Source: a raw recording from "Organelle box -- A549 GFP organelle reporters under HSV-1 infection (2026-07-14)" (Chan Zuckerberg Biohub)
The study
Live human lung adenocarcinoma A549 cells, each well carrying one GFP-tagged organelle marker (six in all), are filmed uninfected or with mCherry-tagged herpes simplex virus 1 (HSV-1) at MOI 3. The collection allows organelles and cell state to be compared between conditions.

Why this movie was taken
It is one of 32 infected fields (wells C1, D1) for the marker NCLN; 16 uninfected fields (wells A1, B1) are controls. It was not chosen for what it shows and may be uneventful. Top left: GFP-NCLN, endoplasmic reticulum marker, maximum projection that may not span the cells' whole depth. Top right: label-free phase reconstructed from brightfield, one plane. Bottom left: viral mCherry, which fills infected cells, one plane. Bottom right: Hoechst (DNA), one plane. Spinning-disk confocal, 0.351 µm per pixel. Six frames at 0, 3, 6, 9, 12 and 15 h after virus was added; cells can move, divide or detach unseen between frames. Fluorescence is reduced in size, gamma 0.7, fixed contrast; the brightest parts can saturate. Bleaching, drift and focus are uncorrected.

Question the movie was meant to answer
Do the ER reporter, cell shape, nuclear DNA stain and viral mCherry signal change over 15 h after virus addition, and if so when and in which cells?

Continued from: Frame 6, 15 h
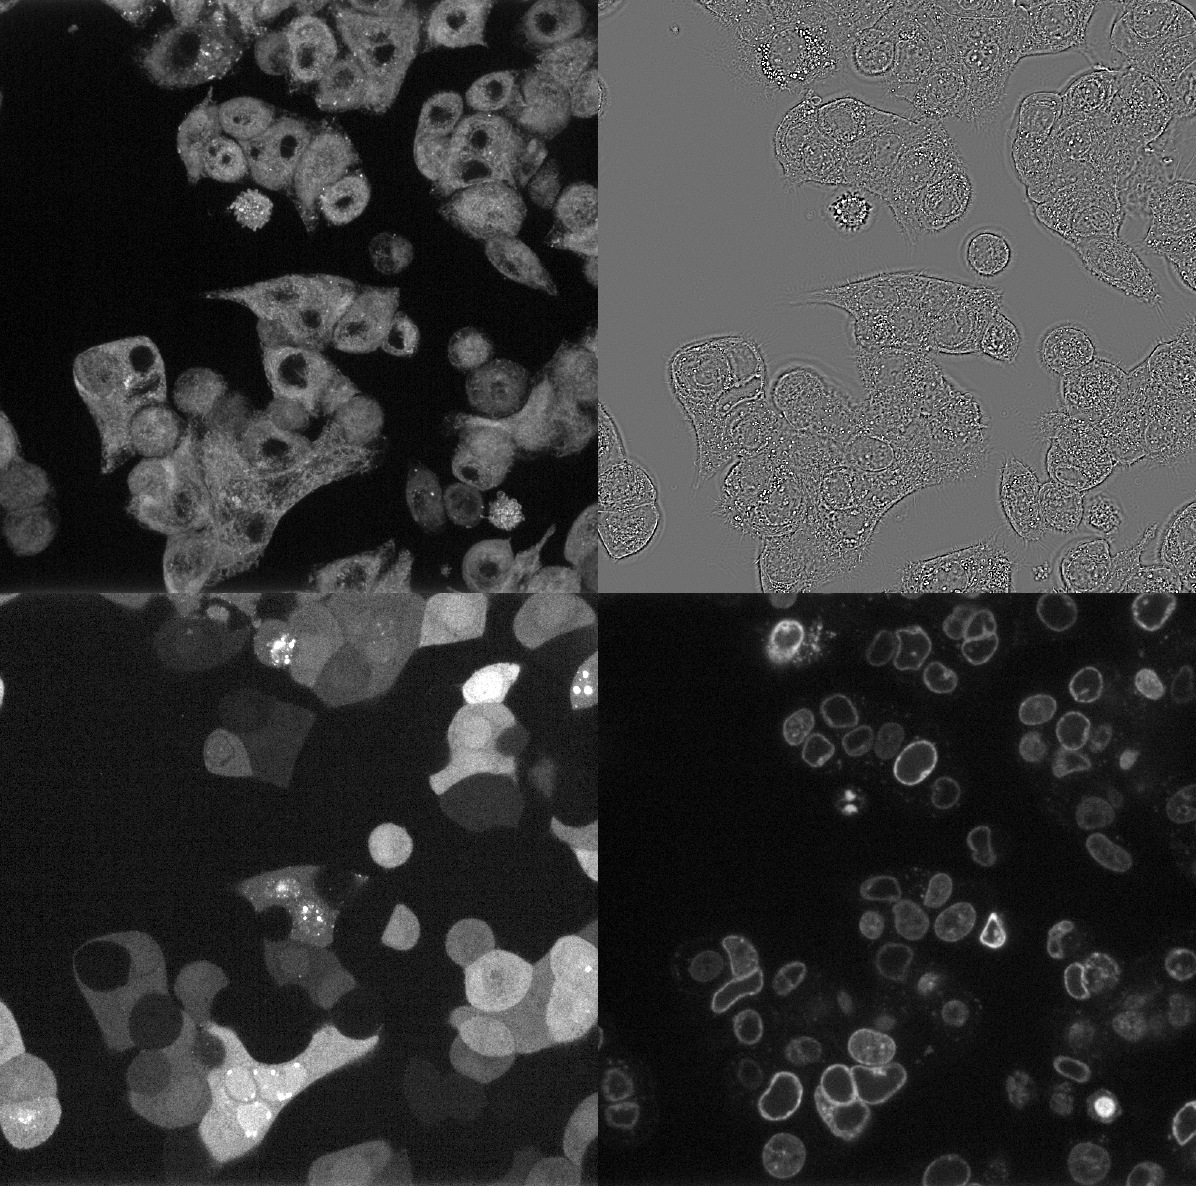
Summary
HSV-1 turns A549 cells into sites of viral protein production and probably DNA replication, presumably drawing on the ER mapped by GFP-NCLN. At 0-3 h the infection was nearly silent: cells were mostly spread, NCLN filled their cytoplasm and mCherry was absent or a bare trace in two or three cells. By 6 h about a dozen cells carried mCherry, and the share of nuclei in positive cells rose from about 15% at 6 h to 31% at 9 h, 64% at 12 h and 82% at 15 h. Such staggering probably reflects differing dose and speed of the viral program, plus possible later spread.

Host DNA moved to the nuclear edge, mainly in mCherry-positive cells: strongly rimmed nuclei rose from 2% at 0-3 h to 36% at 15 h, consistent with expanding replication compartments, and by 9-15 h mCherry filled several DNA-rimmed nuclei. The epithelium retracted and rounded between 3 and 12 h, its cover falling from about 72% to 46% of the field, then levelled off; most cells stayed attached. NCLN persisted, becoming mesh-like and then streaky in one multinucleate cell. A few blebbed bodies appeared, one at a site occupied since 0 h, without widespread lysis.

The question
The movie, with the uninfected fields, answers most of this. Viral mCherry is clearest: at most a trace at 3 h, present in a minority at 6 h, then brighter and in more cells through 15 h. DNA changes are convincing from 6 h and strongest in mCherry-positive cells; three uninfected fields keep 5% or fewer strongly rimmed nuclei throughout. The slight field-wide smoothing at 3 h is within control variation. Cell shape changes from 6 h in positive and negative cells alike. Uninfected fields instead gain cover over 15 h and two other infected fields also shrink, so retraction is associated with infection, but this field does not show that a retracting cell is itself expressing virus. NCLN is reorganised most clearly in the multinucleate cell at 9-15 h. Its general dimming is not a clear viral effect: uninfected fields dim too, by about a quarter against about 44% here, and strongly positive and negative cells are equally bright at 15 h, so bleaching probably explains much of it.

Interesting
1. Viral mCherry appears as specks in a hollow peninsula nucleus at 12 h, then as coarse foci with whole-cell signal at 15 h, whereas many cells show diffuse signal first. The foci may be replication or capsid-assembly sites. The sequence is fairly secure; their identity is not. Test: identify the tag, stain ICP8 and capsid protein, and image every 15 min.

2. A large upper-island nucleus keeps a bright DNA rim from 9 to 15 h with at most a trace of mCherry. Chromatin displacement may precede detectable reporter, or have another cause. Confidence is moderate because Hoechst is one plane. Test: stain ICP4 and ICP8, take z-stacks, and block viral DNA synthesis with acyclovir.

3. A cell encircled by an mCherry-positive neighbour stays negative at 12 and 15 h, and two abutting rounded cells keep different mCherry levels across a sharp line, while the lower island's clustered nuclei share mCherry from its first faint appearance at 6 h. Neighbours may differ in susceptibility or timing, and the cluster may be an early fusion or a cell that was already multinucleate. The contrast is clear; the explanations are tentative. Test: mix cells with two membrane or nuclear labels, block glycoprotein B, and image more often.

